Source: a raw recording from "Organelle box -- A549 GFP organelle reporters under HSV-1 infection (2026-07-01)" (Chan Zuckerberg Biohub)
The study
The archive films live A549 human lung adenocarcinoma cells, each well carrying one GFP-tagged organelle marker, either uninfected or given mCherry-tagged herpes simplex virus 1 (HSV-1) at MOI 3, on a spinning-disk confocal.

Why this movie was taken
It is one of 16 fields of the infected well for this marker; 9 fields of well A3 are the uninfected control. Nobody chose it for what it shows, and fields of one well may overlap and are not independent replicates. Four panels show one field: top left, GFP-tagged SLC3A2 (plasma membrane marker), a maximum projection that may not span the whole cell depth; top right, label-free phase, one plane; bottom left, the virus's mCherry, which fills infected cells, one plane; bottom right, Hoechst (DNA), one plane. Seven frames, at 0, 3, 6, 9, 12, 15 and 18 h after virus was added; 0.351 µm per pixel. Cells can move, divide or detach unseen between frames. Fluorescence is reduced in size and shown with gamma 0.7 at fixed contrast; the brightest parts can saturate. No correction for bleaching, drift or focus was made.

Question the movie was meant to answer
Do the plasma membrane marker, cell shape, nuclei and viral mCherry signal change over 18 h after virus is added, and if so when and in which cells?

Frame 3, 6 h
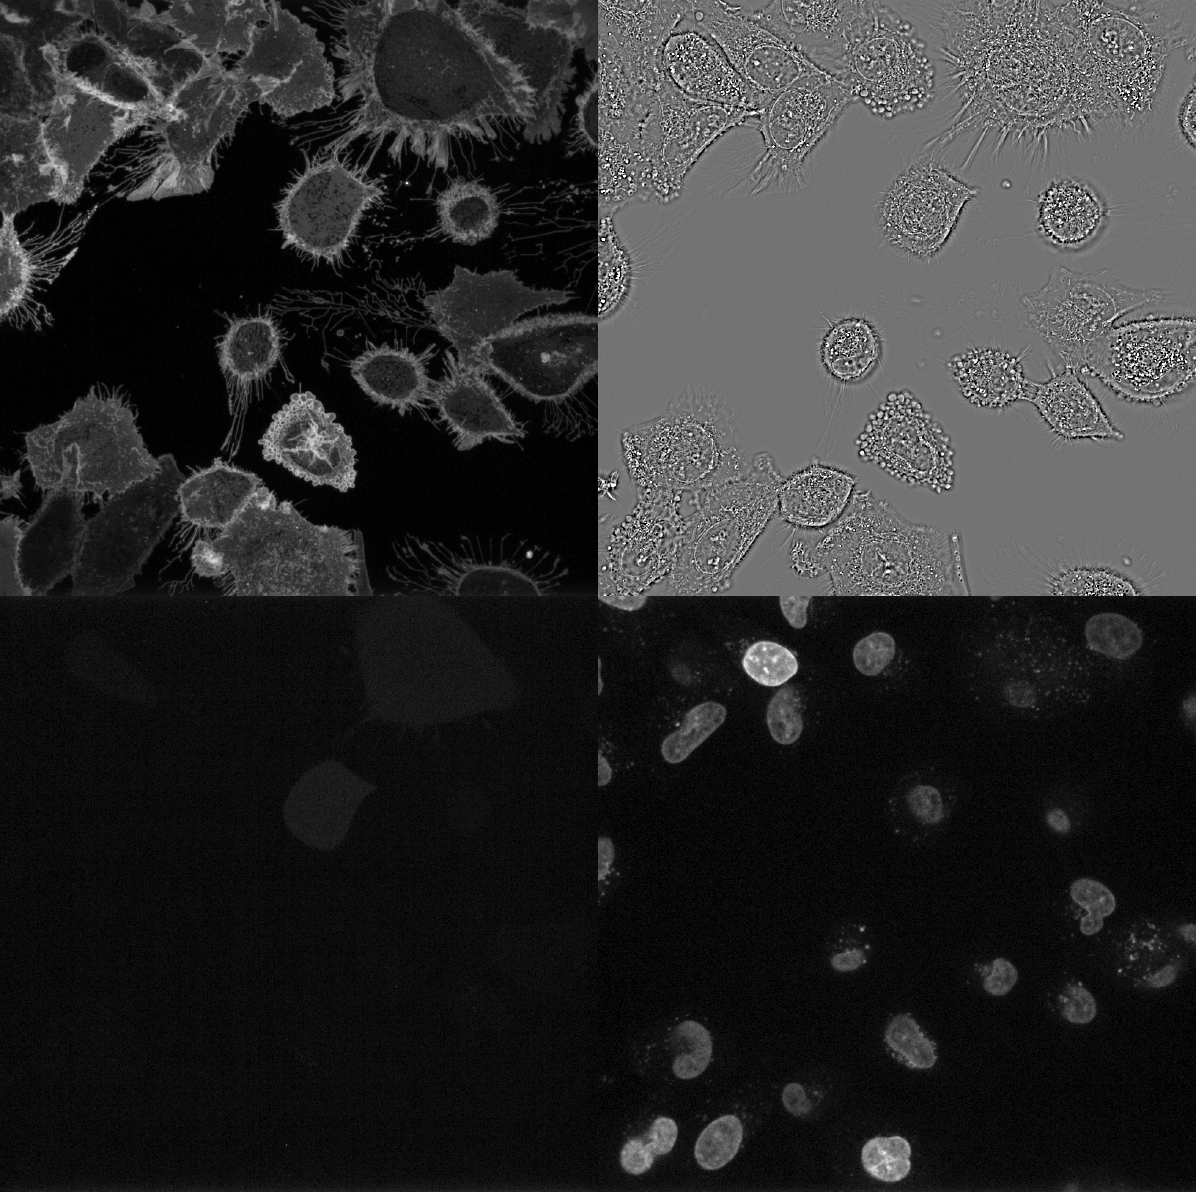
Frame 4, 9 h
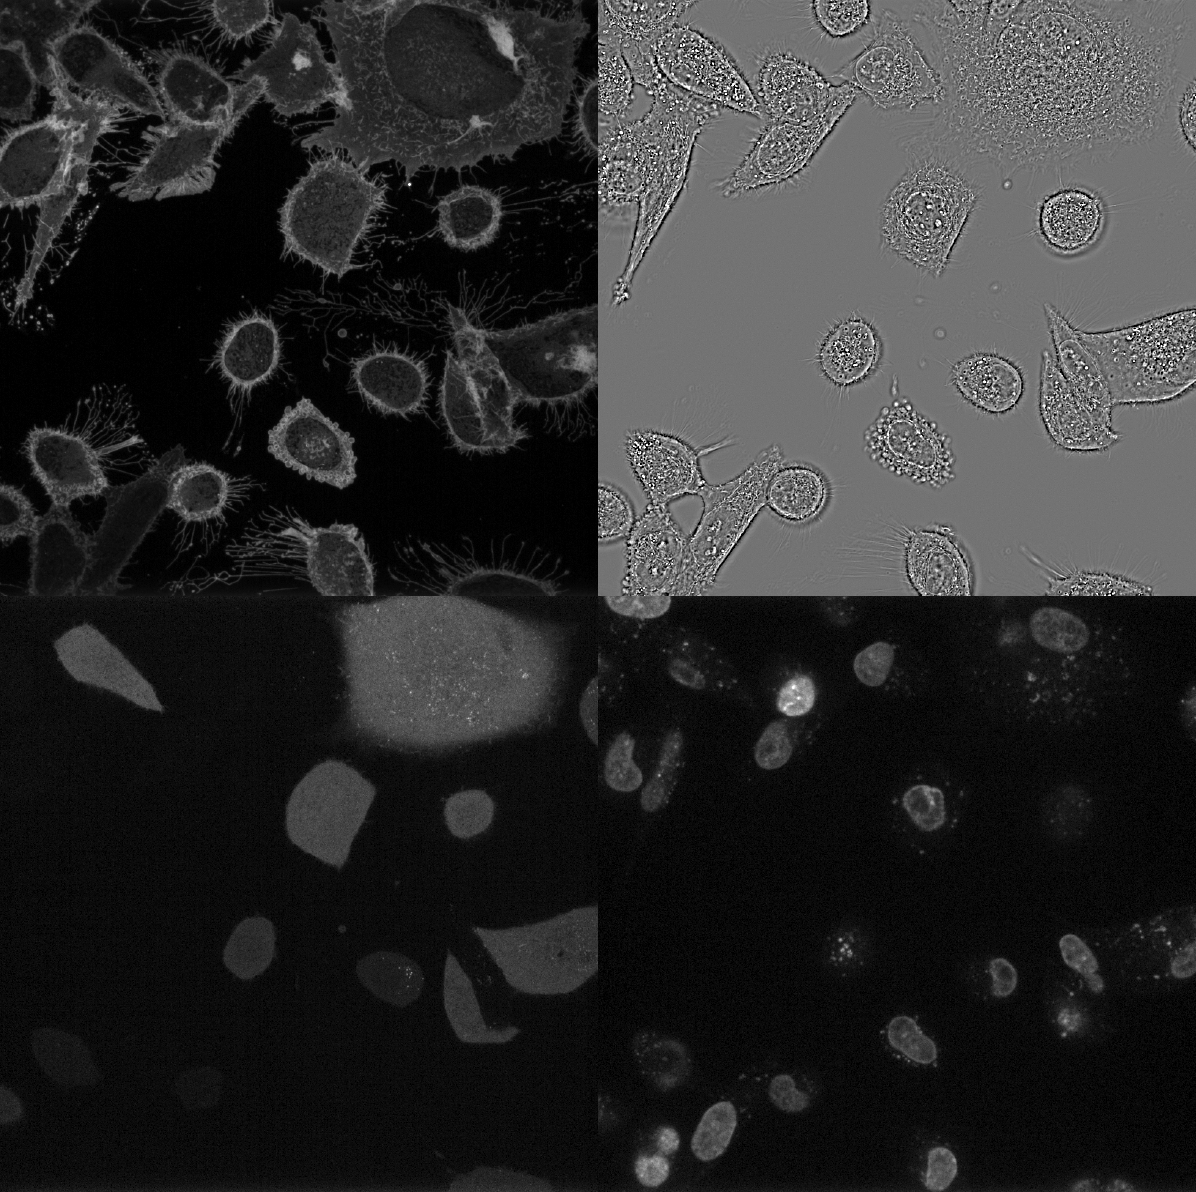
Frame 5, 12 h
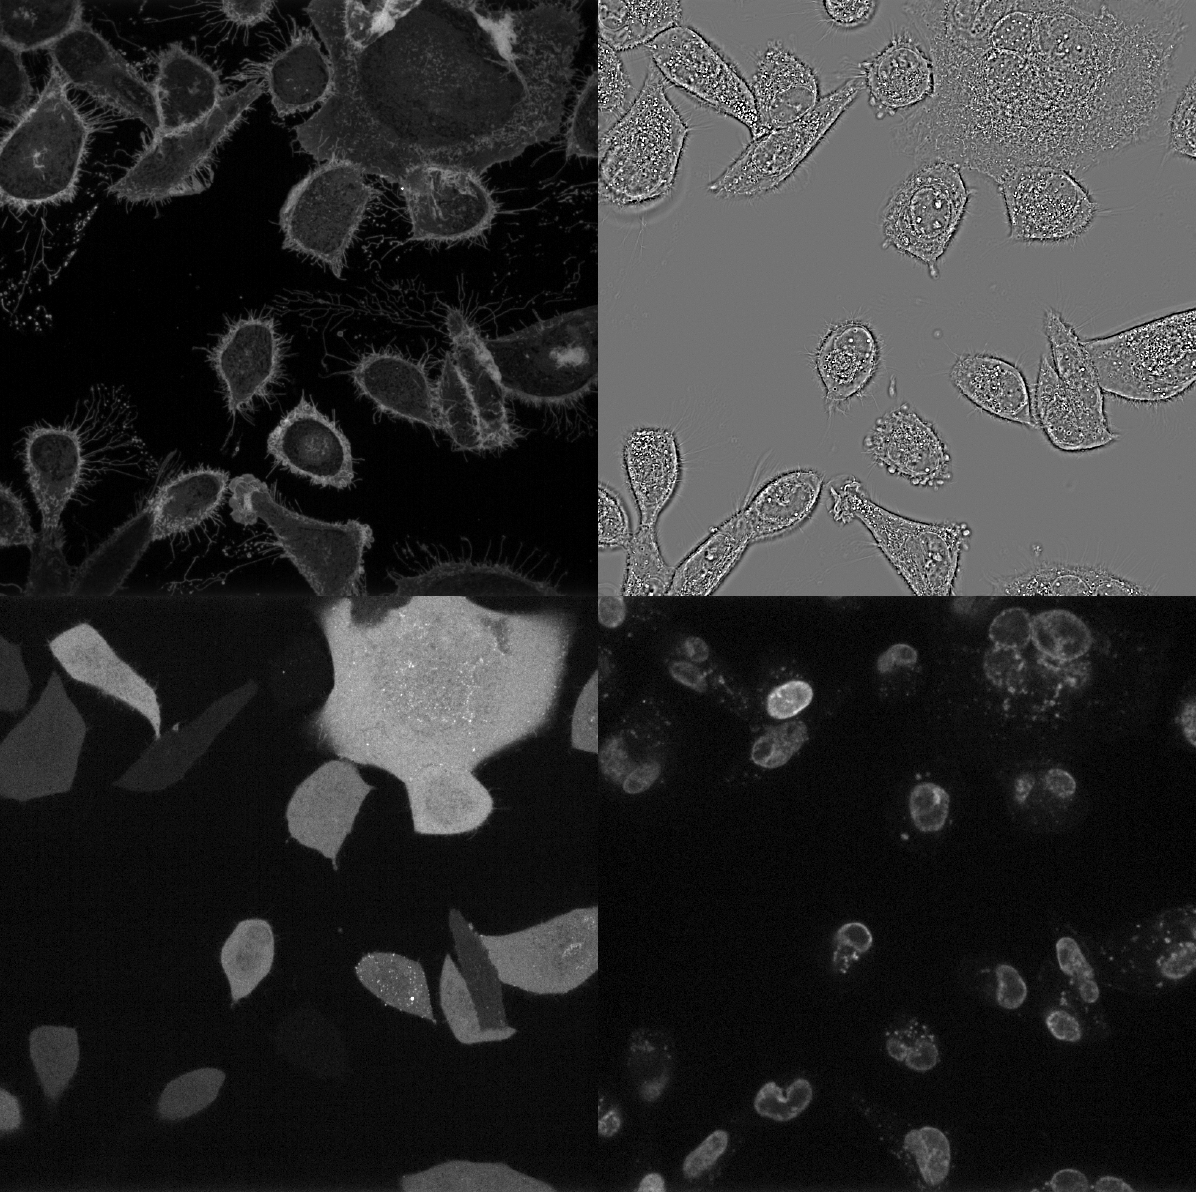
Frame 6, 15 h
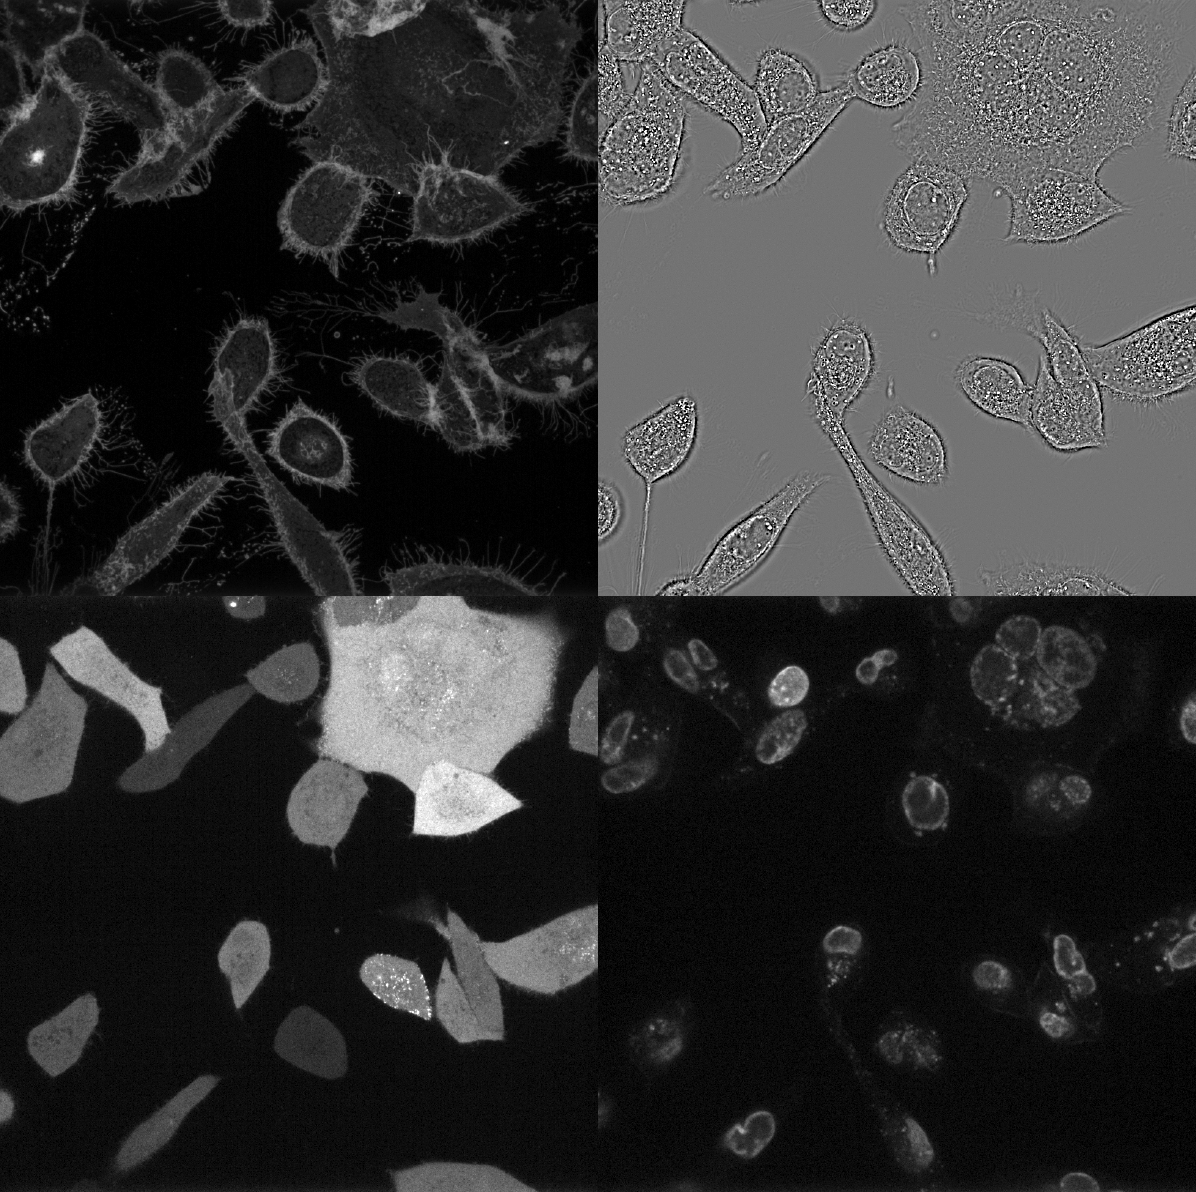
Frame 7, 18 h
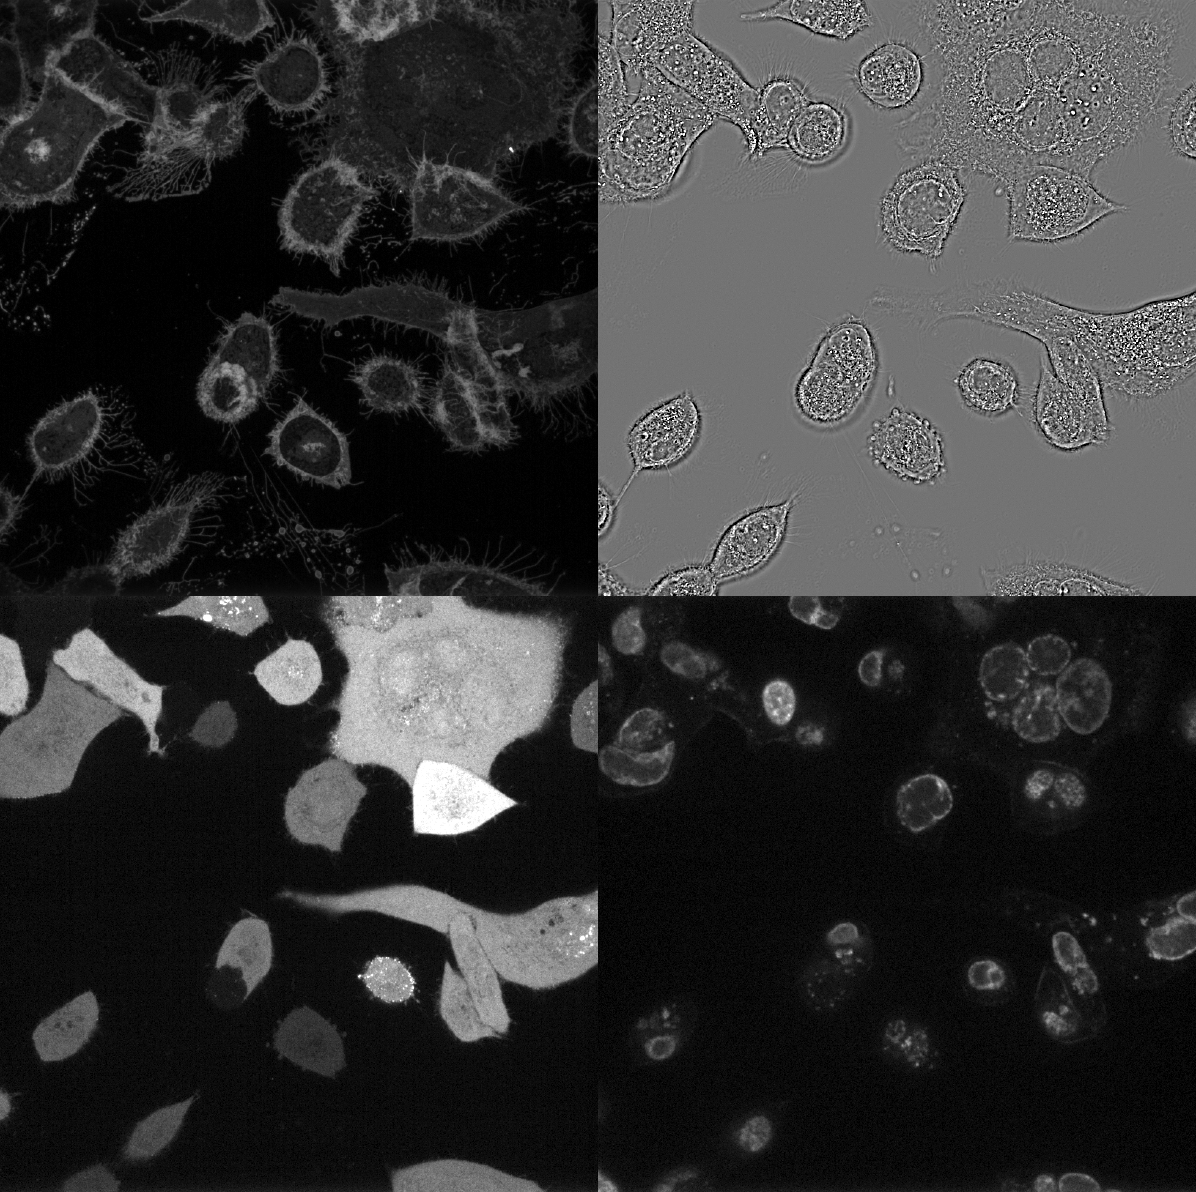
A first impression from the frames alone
Ring-like or juxtanuclear SLC3A2 inside infected cells, possibly CD98 heavy chain redirected to the nuclear membrane or Golgi. Seen: as surface signal falls, bright SLC3A2 patches or arcs appear inside some outlines at 12-18 h. Known, recalled and to be verified: Hirohata and colleagues (J Virol, 2015) reported that HSV-1 recruits CD98 heavy chain and beta1 integrin to the nuclear membrane for viral de-envelopment. Inference: this movie's marker could be a host factor used by the virus, so the pattern may be nuclear-rim recruitment rather than plain endocytosis. In a projection of tall cells, surface folds or an enclosed cell can look the same.

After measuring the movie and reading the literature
Cell-surface protein gathers beside nuclei in few infected cells
Late in herpes infection a few cells show a bright clump of a normally surface-bound protein at the cell centre, in some cases probably inside the cell, with no measurable outline around the nucleus; whether the virus causes it is untested.

SLC3A2 (CD98 heavy chain) is normally at the cell surface. The first reader saw it inside contracted infected cells at 12-18 h and asked whether HSV-1 had drawn it to the nuclear membrane or Golgi. What would decide that, an organelle marker and single-plane GFP, is not in these movies, and cause by virus cannot be tested with one well per condition.

The patch is there. In the upper-left cell a compact GFP patch lies between nuclear lobes by 12 h and grows from 31 to 68 um2 by 18 h, 2.5-4.5 times its surroundings; the blebbing cell has a central patch too.

A maximum projection could make a surface fold look internal. I therefore asked whether the single-plane mCherry, which fills the cell, is dimmer there. Among six hand-picked cells, four show a shadow against depth-matched placements, and three, including both named cells, also show it in low-Hoechst pixels. In those three an internal body is favoured, though a deep invagination is possible. The result does not generalise: among automatically outlined infected cells at 15 and 18 h, 18 of 83 cell-frames had a patch and only 7 of 18 a shadow.

The nuclear-rim reading is not confirmed. Median rim excess is -0.03 to -0.06 in four infected fields, against +0.11 to +0.14 with an artificial 20% rim. A weaker or rarer rim remains open. The obvious 18 h ring looks like a rounded cell end over a neighbour.

Patches or small ring vesicles appear in some cells of all three other infected fields, from one well. A 32-cell uninfected sheet at 18 h shows no comparable compact patch, but uninfected fields contain bright cells with central granules, and automatic counts did not separate the conditions. In two of the three best cells, bright central GFP preceded viral mCherry. This weakens a viral cause.

No paper comes with the data. The nearest opened paper, PMC7948757, shows early endosomes gathering round a juxtanuclear Golgi/TGN region in HSV-1-infected cells; a review, PMC8146395, places CD98 heavy chain at the nuclear membrane instead. What remains new is only that SLC3A2 may be a cargo of such a cluster in some A549 cells. I put that kind of internal cluster at 50% for the named cells, unspecific endocytosis or rounding at 28% and a fold at 15%. The archive's 3D GFP stacks are the next test.

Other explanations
1. Ordinary endocytosis or rounding/stress clustering, not virus-specific: about 28%. For: central granules or folds in uninfected cells and at 0-6 h; counters not different. Against: no comparable compact patch in the 32-cell control sheet at 18 h.
2. Surface fold, invagination or overlapping cell, made to look internal by the projection: about 15% for the two named patches, more likely than not for unselected patches without a shadow (11 of 18), and favoured for the ring at (225, 395). For: projection; early star patterns resemble folds. Against in the named cells: mCherry shadow. A deep invagination could give one too.
3. CD98 heavy chain recruited to the nuclear membrane: about 5% as the cause of the patches. For: reported biology (PMC8146395). Against: patch beside lobes, no common 20% rim. A weak or rare rim is open.
4. Bleed-through or display artefact: about 2%. Against: GFP opposes mCherry in the clearest cells, no consistent Hoechst relation, no clipping.

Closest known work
NEAREST OPENED: PMC7948757 (Scherer 2021, passages read). HSV-1 in HFF cells: early endosomes, mitochondria and microtubules gather round the Golgi/TGN region, then spread as it fragments; late cells round, bleb and have indented nuclei. Same: central membrane cluster in rounded or blebbing infected cells. Differs: other markers and cells; no SLC3A2 in the passages read. Left as new: only that SLC3A2 may be a cargo of such a cluster in some A549 cells.
PMC8146395 (review, passages read): CD98 heavy chain and beta1 integrin recruited to the nuclear membrane in HSV-1 infection (citing Hirohata 2015); without UL34, CD98hc is dispersed. Same protein; differs in place. Hirohata 2015 itself was not found in the open collection and not opened.
PMC8262985 (passages read): recycling endocytic membranes supply the HSV-1 envelope; transferrin receptor accumulates centrally when CHMP4C is depleted. Same pathway, other cargo.
PMC7539533 (passages read): HSV-1 surface proteomics; no main-text hit for SLC3A2 or CD98, tables not seen.
PMC8706699 (opened): no match for CD98 or integrin.

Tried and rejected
First mCherry test used random placements anywhere in the cell: 8 of 12 cell-frames at fraction 0.000, others 0.078, 0.091, 0.385, 0.146. Replaced by depth-matched placements, a low-Hoechst check and an unselected count, which narrowed the claim.
Nuclear-rim profile without excluding cell edges: confounded by rounding; replaced by a check.
Ring-template detector missed visible vesicles in B_3_1; its low counts are not evidence of absence.
Puncta per 100 um2 rose from 0 to 18 h in B_3_1 (2.55 to 3.78) and B_3_5 (1.85 to 2.81), but also in control A_3_7 (1.76 to 2.52). Nuclei with a patch at 18 h: infected 9/18, 9/22, 13/35, 9/20; control 10/31, 20/49. Ruffles trigger both counters; they do not support enrichment.
B_3_1 and B_3_5 vesicles: mCherry correlations lay below the shift null in 3 of 6 cells and within it in 3; radial profiles averaged peaks, not ring centres. Their lumen and plane are unresolved.

